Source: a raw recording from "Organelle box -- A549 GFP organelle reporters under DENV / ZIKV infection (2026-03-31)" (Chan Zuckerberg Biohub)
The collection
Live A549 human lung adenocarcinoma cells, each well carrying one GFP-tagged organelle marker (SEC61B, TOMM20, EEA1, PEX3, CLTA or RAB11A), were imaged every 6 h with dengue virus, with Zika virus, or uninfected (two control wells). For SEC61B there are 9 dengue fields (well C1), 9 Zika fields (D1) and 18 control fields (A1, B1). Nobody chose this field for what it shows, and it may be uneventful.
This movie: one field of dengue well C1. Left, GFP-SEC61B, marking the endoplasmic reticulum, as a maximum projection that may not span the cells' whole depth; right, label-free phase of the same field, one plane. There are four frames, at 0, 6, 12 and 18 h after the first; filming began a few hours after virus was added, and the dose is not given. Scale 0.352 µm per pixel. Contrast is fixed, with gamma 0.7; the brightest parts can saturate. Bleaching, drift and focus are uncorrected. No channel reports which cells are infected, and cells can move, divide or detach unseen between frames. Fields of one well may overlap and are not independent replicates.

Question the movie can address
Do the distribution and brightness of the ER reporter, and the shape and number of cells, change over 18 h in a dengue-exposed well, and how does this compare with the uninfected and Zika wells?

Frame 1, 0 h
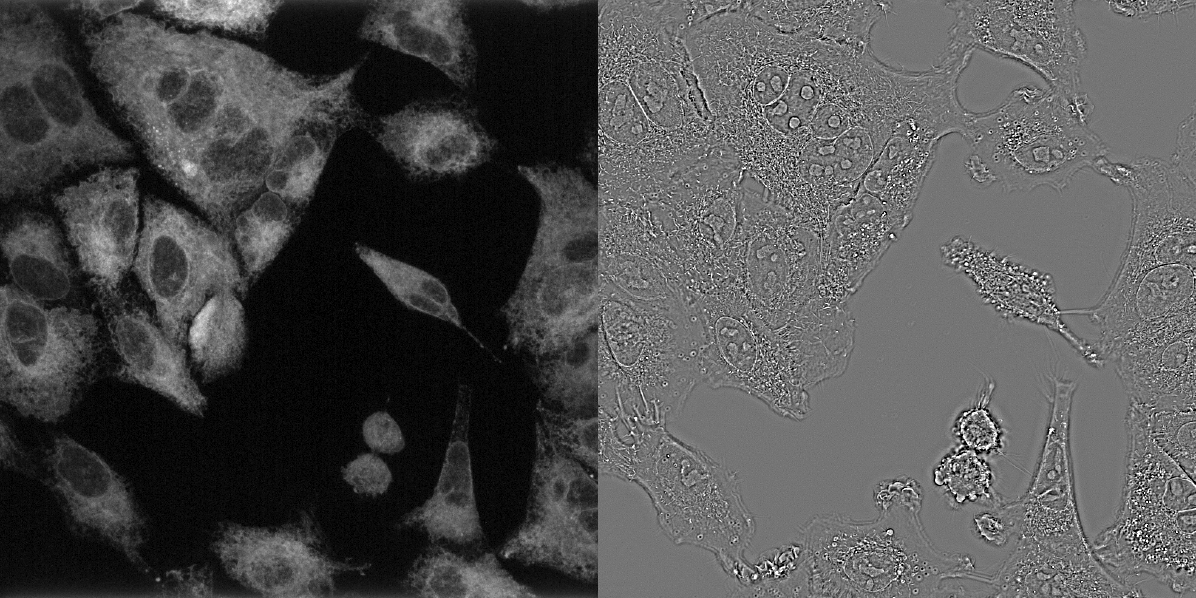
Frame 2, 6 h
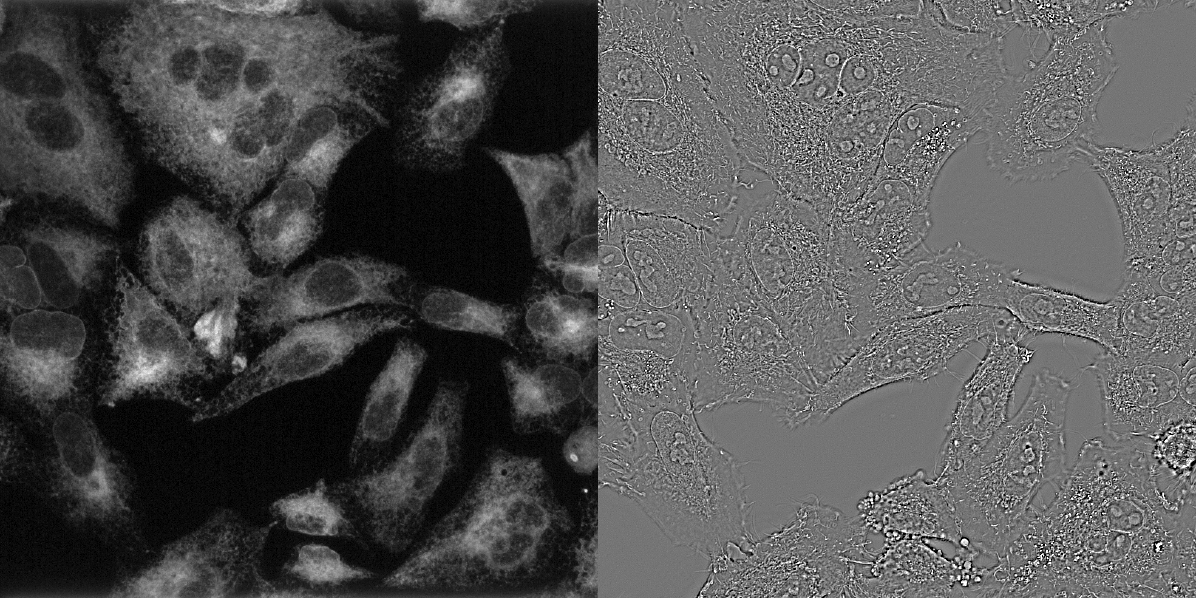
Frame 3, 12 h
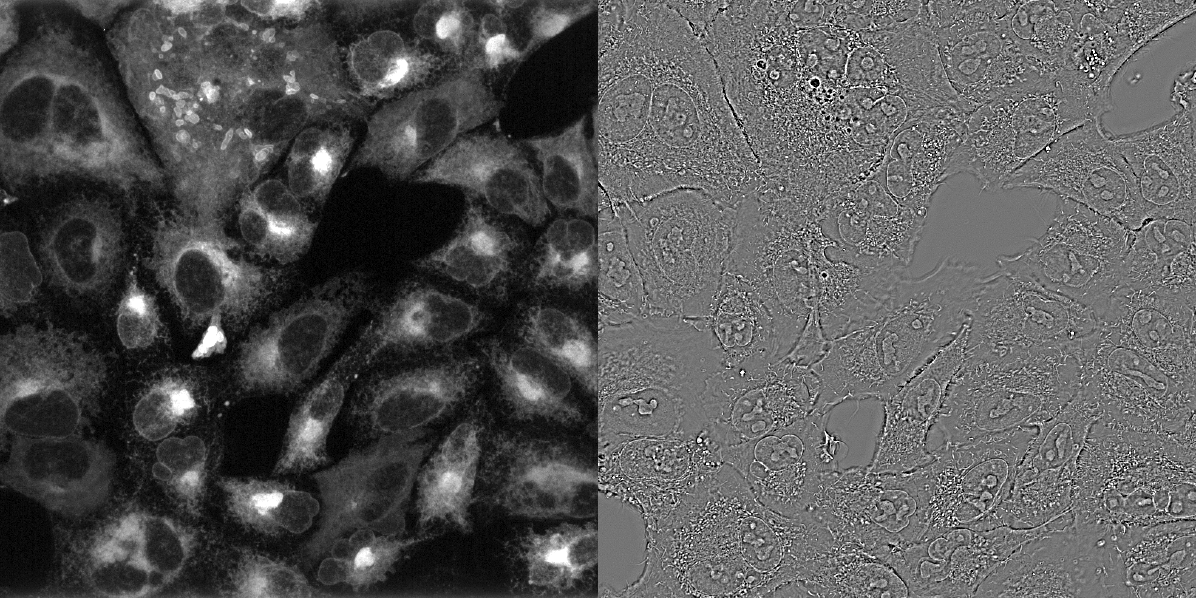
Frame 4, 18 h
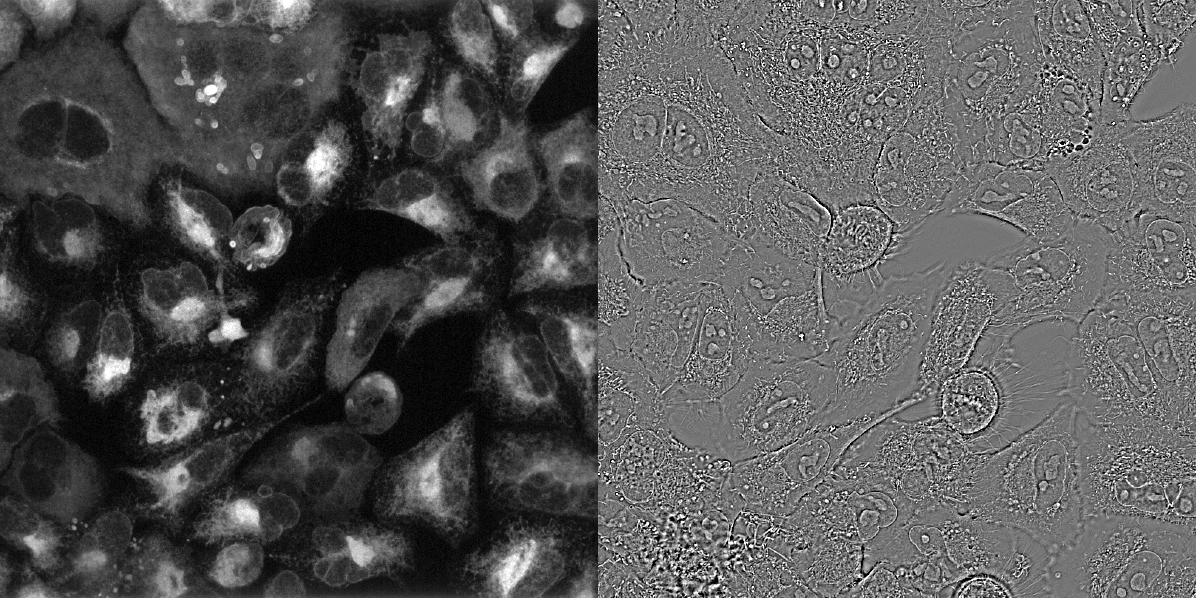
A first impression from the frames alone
Many cells gather SEC61B into a perinuclear mass within one 6 h interval. At 6 h a few cells have only a mild patch beside the nucleus. By 12 h many cells that are not all in contact carry an intense, partly saturated mass, and the masses persist at 18 h. Strongly concentrated reporter goes from 0.3% to 2.5% of cell area, while three control fields stay at or below 0.2% (earlier measurements). Virus-driven ER remodelling is the leading explanation. Such a common onset suggests either near-simultaneous infection or a well-wide signal such as ER stress, interferon or a medium effect. Peripheral ER survives in these cells, so this is local accumulation, not complete collapse.

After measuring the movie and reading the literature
Dengue-exposed cells pack their ER beside the nucleus
In one dengue-exposed field about 22 of 35 cells had a bright clump of an ER marker beside the nucleus at 12 h, against about 3 of 26 at 6 h and almost none in uninfected wells; infection was not tested in these cells, and published work already describes such clumps in flavivirus infection.

Three things are untested and limit everything below: whether these cells are infected, whether the masses contain viral replication machinery, and whether other infected wells behave alike. The files hold no antigen channel, no inactivated-virus control and one well per virus.

The endoplasmic reticulum (ER) of a resting A549 cell is a net, a little denser beside the nucleus. That is how this dengue-exposed field looks at 0 h and mostly at 6 h. At 12 h many cells hold a compact bright body beside or in a notch of the nucleus, and such bodies remain at 18 h. By eye on outlined frames, about 3 of 26 cells have one at 6 h and 22 of 35 at 12 h. Automatic counts are 0, 4, 25 and 31, covering 0, 0.17, 2.07 and 2.04% of cell area. Two hand-followed cells jump from about three to above seven times their median between 6 and 12 h. The observation is confirmed.

Some measurements weaken the wider reading. Mild patches at 6 h are no commoner than in mock. A smaller local window lowers the 12 and 18 h counts to 11 and 5, though mock stays at 0. Mean brightness is nearly flat in the main movie, which suggests redistribution, but rises in DENV_7, and saturation clips the peaks. A maximum projection can stack different depths and hide others, so volume and true density are unknown. Mock movies have the same projection and contrast and lack the masses, so processing alone is unlikely to produce them.

The pattern follows exposure in all 5 other movies opened. Two more dengue fields of the same well have 30 masses each at 12 h; the Zika field has 13 at 6 h; mock fields have 0-2. Mock cells as crowded as the dengue cells do not show it, and Zika cells show it at lower cover, so crowding is a poor explanation.

The best explanation is the perinuclear compartment that flaviviruses make from ER. It was filmed in HeLa cells with Zika and stated for dengue, seen with Sec61beta-GFP over viral double-stranded RNA in Zika-infected U87 cells, and matched by perinuclear ER signal rising with dengue infection in U2OS cells. This remains an inference here.

The first reader's inference from common onset is weaker than stated: six-hour frames define synchrony only to six hours, and virus added once would suffice. Stress or interferon is not excluded.

Nothing is left as new except the A549 setting with this reporter and two viruses side by side. No paper accompanies the record.

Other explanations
1. Well-wide secondary signal (ER stress, interferon): about 0.07. For: scattered cells change within the same interval. Against: cells without masses sit beside cells with them, though unequal responses could do that too. Not excluded.
2. Medium, virus-stock or single-well effect: about 0.04. Against: two mock wells lack it; two separately treated virus wells show it. An effect of virus stock common to both is not excluded.
3. Crowding or culture age: about 0.01. Against: mock at 0.82 cover has 1 mass, dengue at 0.82-0.83 has 25-30, Zika at 0.64 has 13.
4. GFP-SEC61B aggregation or organised smooth ER: about 0.01 without infection, because mock cells carry the reporter too; an interaction with infection is open.
5. Focus, thickness, projection, saturation or display: under 0.02. Contrast is fixed, no frames are duplicated, nuclear rims stay sharp, and mock has the same processing. Rounding can explain a few 18 h objects.

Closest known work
Nearest: PMC10754076 (opened, passages). Same: live imaging, flavivirus gathers ER into perinuclear main replication compartments, rising rapidly from 16 hpi for Zika, and text says dengue does so too (Figure S2B-E cited, not seen). Differs: HeLa, RR-mNeonGreen, mainly Zika. Left as new: only the A549 cell line with GFP-SEC61B and dengue and Zika side by side.
PMC7708840 (opened, passages): Zika in U87, Sec61beta-GFP forms a dense central crescent overlapping dsRNA; fixed at 48 h. It also reports minimal effect on overall central-ER volume or density, except reduced central volume with Sec61beta-GFP, so the change there is a dense subdomain.
PMC9640912 (opened, passages): live dengue in U2OS; protease reporter from about 8 hpi, perinuclear ER signal rises with it. Differs: ER-anchored protease reporter.
PMC11915877 (abstract only): JEV NS1 concentrates perinuclear ER.
PMC8540793 (abstract only): dengue convoluted membranes.

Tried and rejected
The 2.5x criterion also marks ordinary central ER in mock. A cut at 3x the field median depends on cell-to-cell expression and gives 2.6-5% in mock. A 61-px window was kept only as a sensitivity check because large masses raise their own local mean. No duplicate frames; several shift estimates exceed 10 px and are unreliable with moving cells, but the mass count does not depend on registration. Automatic cell segmentation was not attempted; cell totals are by eye.

